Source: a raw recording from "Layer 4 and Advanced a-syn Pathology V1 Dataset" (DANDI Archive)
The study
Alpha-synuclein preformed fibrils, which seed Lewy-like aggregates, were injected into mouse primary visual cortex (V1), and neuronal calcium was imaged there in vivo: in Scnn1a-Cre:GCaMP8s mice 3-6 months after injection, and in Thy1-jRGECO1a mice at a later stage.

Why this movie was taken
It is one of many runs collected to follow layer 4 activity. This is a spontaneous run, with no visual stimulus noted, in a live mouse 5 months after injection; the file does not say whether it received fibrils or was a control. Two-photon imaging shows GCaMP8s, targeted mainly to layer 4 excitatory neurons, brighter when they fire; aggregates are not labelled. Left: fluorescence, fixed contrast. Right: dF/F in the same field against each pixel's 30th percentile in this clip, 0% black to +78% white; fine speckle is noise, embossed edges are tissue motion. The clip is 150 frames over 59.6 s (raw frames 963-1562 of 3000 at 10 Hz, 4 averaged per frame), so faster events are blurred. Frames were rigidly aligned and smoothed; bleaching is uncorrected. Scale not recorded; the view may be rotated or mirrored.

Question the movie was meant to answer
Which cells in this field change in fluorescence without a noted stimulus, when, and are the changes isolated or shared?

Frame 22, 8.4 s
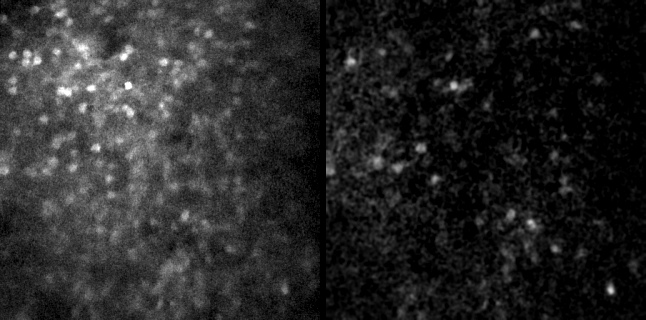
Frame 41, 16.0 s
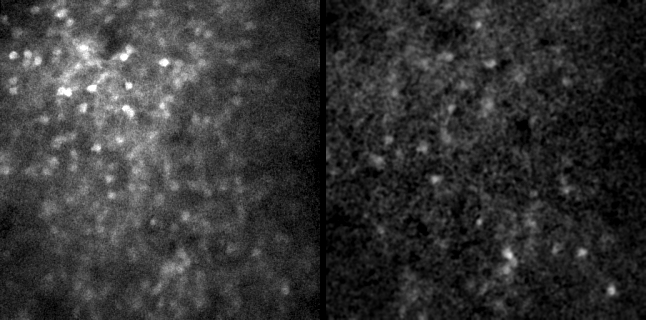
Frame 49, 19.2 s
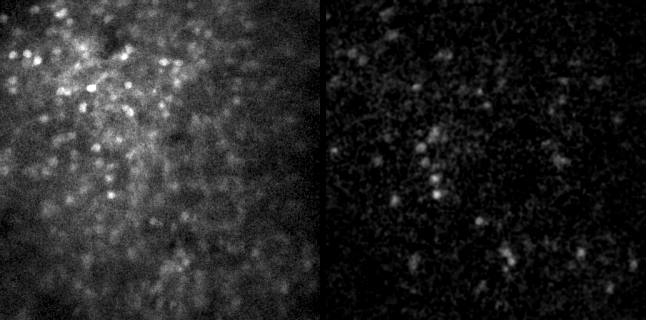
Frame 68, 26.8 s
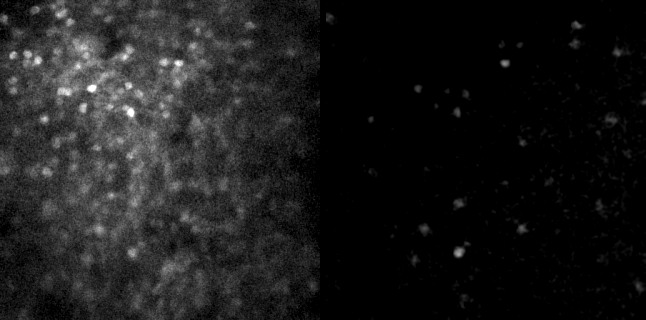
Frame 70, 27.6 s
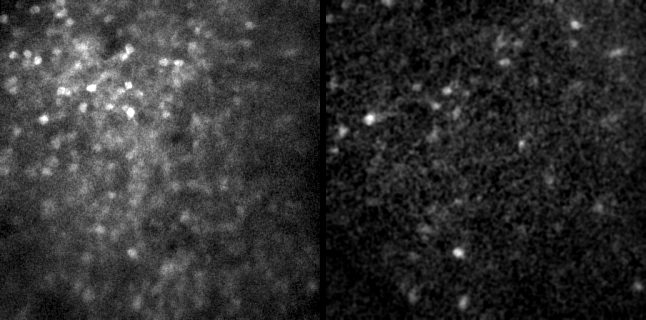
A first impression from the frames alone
The same small set of layer 4 neurons seems to come back together three times, and two interleaved sets may share the line. Seen: the loose group at 41.2-44.0 s lies at nearly the same places as cells already raised at 8.4-15.2 s and in the string at 18.4-20.4 s. The first and third bright string members are raised together at 8.4, 10.0, 13.6, 15.2, 18.4, 41.2 and 43.2-44.0 s. A cell to the side joins them at 8.4-10.0 s and again at 41.2-43.2 s. Two other cells in the same line, one of them the end member that leads at 35.2 s, are raised together at 22.0 and 30.4-34.0 s, when the first pair is weak. The notes stress neurons returning with different partners, but did not recognise this repeated set. Known: mouse V1 shows recurring spontaneous ensembles. Inference: intermixed neighbours may belong to different sets selected by different thalamic or recurrent inputs. Only the 18.4 s occurrence falls near clear tissue motion, so motion alone does not explain the repeats.

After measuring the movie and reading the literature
Two nearby neurons brighten together in two periods
In a one-minute recording from one mouse's visual cortex, two of the six neurons examined brightened together in two periods about 20 seconds apart, but distant cells did the same and slow changes of focus could explain part of it.

The tests that failed come first. Of six named cells, only two are up in both periods and dim between them. Across the field 27 of 143 sites behave this way, while independently shifted traces give up to 27 at the 95th percentile. The proposed second set does not beat shifted traces. The decisive test for focus, an activity-independent channel or z-stack, cannot be run.

What is seen is narrower. The string members at (97,147) and (109,178) are the same round spots at 8-20 s and 41-46 s and are dark at 26-37 s. Their traces correlate at 0.87-0.91 under three background methods, above 135 of 135 circular shifts and 99.3% of 904 nearby pairs. Without the moving stretch near 15-20 s it is 0.89. The first cell stays raised from 7 to 20 s, so these are two shared periods, not three returns.

The side cell is dark at 18.4 s and has its own peaks at other times. The second pair correlates at 0.48, reached by 8% of shifts, and its end member is also raised with the first pair at 18.4 and 41-44 s. One cell, (112,165), does oppose the first pair after the field-median trace is removed (-0.46 and -0.55, below all shifts), but the end member does not (-0.15 each), and this removal biases correlations downward. One opposing cell is not a second set.

The shared signal is not local: 16 of 141 other sites exceed 0.7 with the pair, the best 137-229 pixels away, and a typical site has 10 such partners.

Focus is therefore a serious rival. Texture between detected cells follows the main cell component at 0.98, with loadings of both signs. Remote texture predicts both cells, and removing it lowers their correlation to 0.64 or 0.39. Texture at 41-45 s slightly favours a return to the state at 8-19 s. But texture includes neuropil activity. For calcium activity, bright neighbours stay visible and rises are faster than falls, though field brightness is also skewed that way. I infer activity as the main cause at 55%, focus at 35%.

In all five other movies correlation patterns persist between halves; specific local pairs appear in two. The same cells could not be relocated. Frame averaging would not create the match, but single-plane imaging could.

The record gives no treatment or analysis and no source paper was found. Recurring V1 ensembles are known (PMC8376248), as is shared spontaneous layer 4 activity (PMC13648356). This is an ordinary example with an unresolved confound.

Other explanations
1. Slow focus change returning to the same depth (35%). For: texture results above; one vessel shadow follows A1/A3 at about 0.5. Against: the other two shadows follow less (0.20-0.47); bright neighbours stay; PMC7318612 notes somata change relatively little with a few microns of z.
2. Shared neuropil or out-of-focus light (within the 10% other). Against: discrete round spots, r unchanged by background method.
3. Two interleaved local sets (about 5%). For: B1 opposes A1 and A3 after field-median removal, also -0.59 and -0.53 with A3 in 0-22 and 22-39 s. Against: B1-B2 does not beat shifts, B2 joins A, A3-B1 is +0.11 in 39-50 s, raw A-B correlations are ordinary. Removing the field median also biases correlations downward, so this opposition may be partly made by the method.
4. Chance overlap of slow traces. Against for A1-A3: 0 of 135 shifts. Not excluded for S, for B1-B2, or for the field-wide count of returning cells. A1-A3 was chosen after viewing, and two periods are few.
5. Fibril pathology: not testable, treatment not recorded.

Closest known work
Nearest: PMC8376248 (opened, passages): recurring spontaneous and evoked ensembles in awake mouse V1, tested with circular shifts and stable for weeks. Same: recurring coactive V1 neurons. Differs: layer 2/3, 5-min sessions, over days. Left as new: only an uncontrolled layer 4 example of two cells over one minute.
PMC13648356 (opened, passages): layer 4 and layer 2/3 activity in mouse V1 is mutually predictable during gray-screen activity. Same: shared spontaneous layer 4 activity. Differs: population prediction, not repeated pairs.
PMC8643497 (opened, passages): fibril-seeded mice have raised pairwise correlation during whisking, not when stationary, in S1 layer 2/3. Differs: area, layer, known treatment.
PMC7318612 (opened, passages): z-motion makes apparent activity changes of either sign in V1 synaptic imaging; closest to rival 1.

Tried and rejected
Annulus contamination as the source of A3-B1 opposition: soma-free background changes raw r only from -0.24 to -0.17. In-plane motion: weak. Frames at 15-20 s: removing them leaves A1-A3 at 0.89. Vessel shadows as a focus gauge: the three disagree. Texture regression: 1-2 components do not predict A3 beyond shifts, 3 and more do; it predicts B2 poorly. Field matching to the same mouse's runs: failed.
PROCESSING: averaging 4 raw frames blurs events under 0.4 s and hides order, but does not create correlation between separate spots. The dF/F percentile does not enter the traces, which come from the left panel. Display clipping touches 1.2% of A1, 0.05% of A3 and 3.5% of B2 pixel values, so it could only flatten peaks slightly. Single-plane imaging could create correlated changes through z movement. The 60 s excerpt was one of many and holds two periods, so recurrence rate cannot be estimated; the 3000 raw frames were not available.

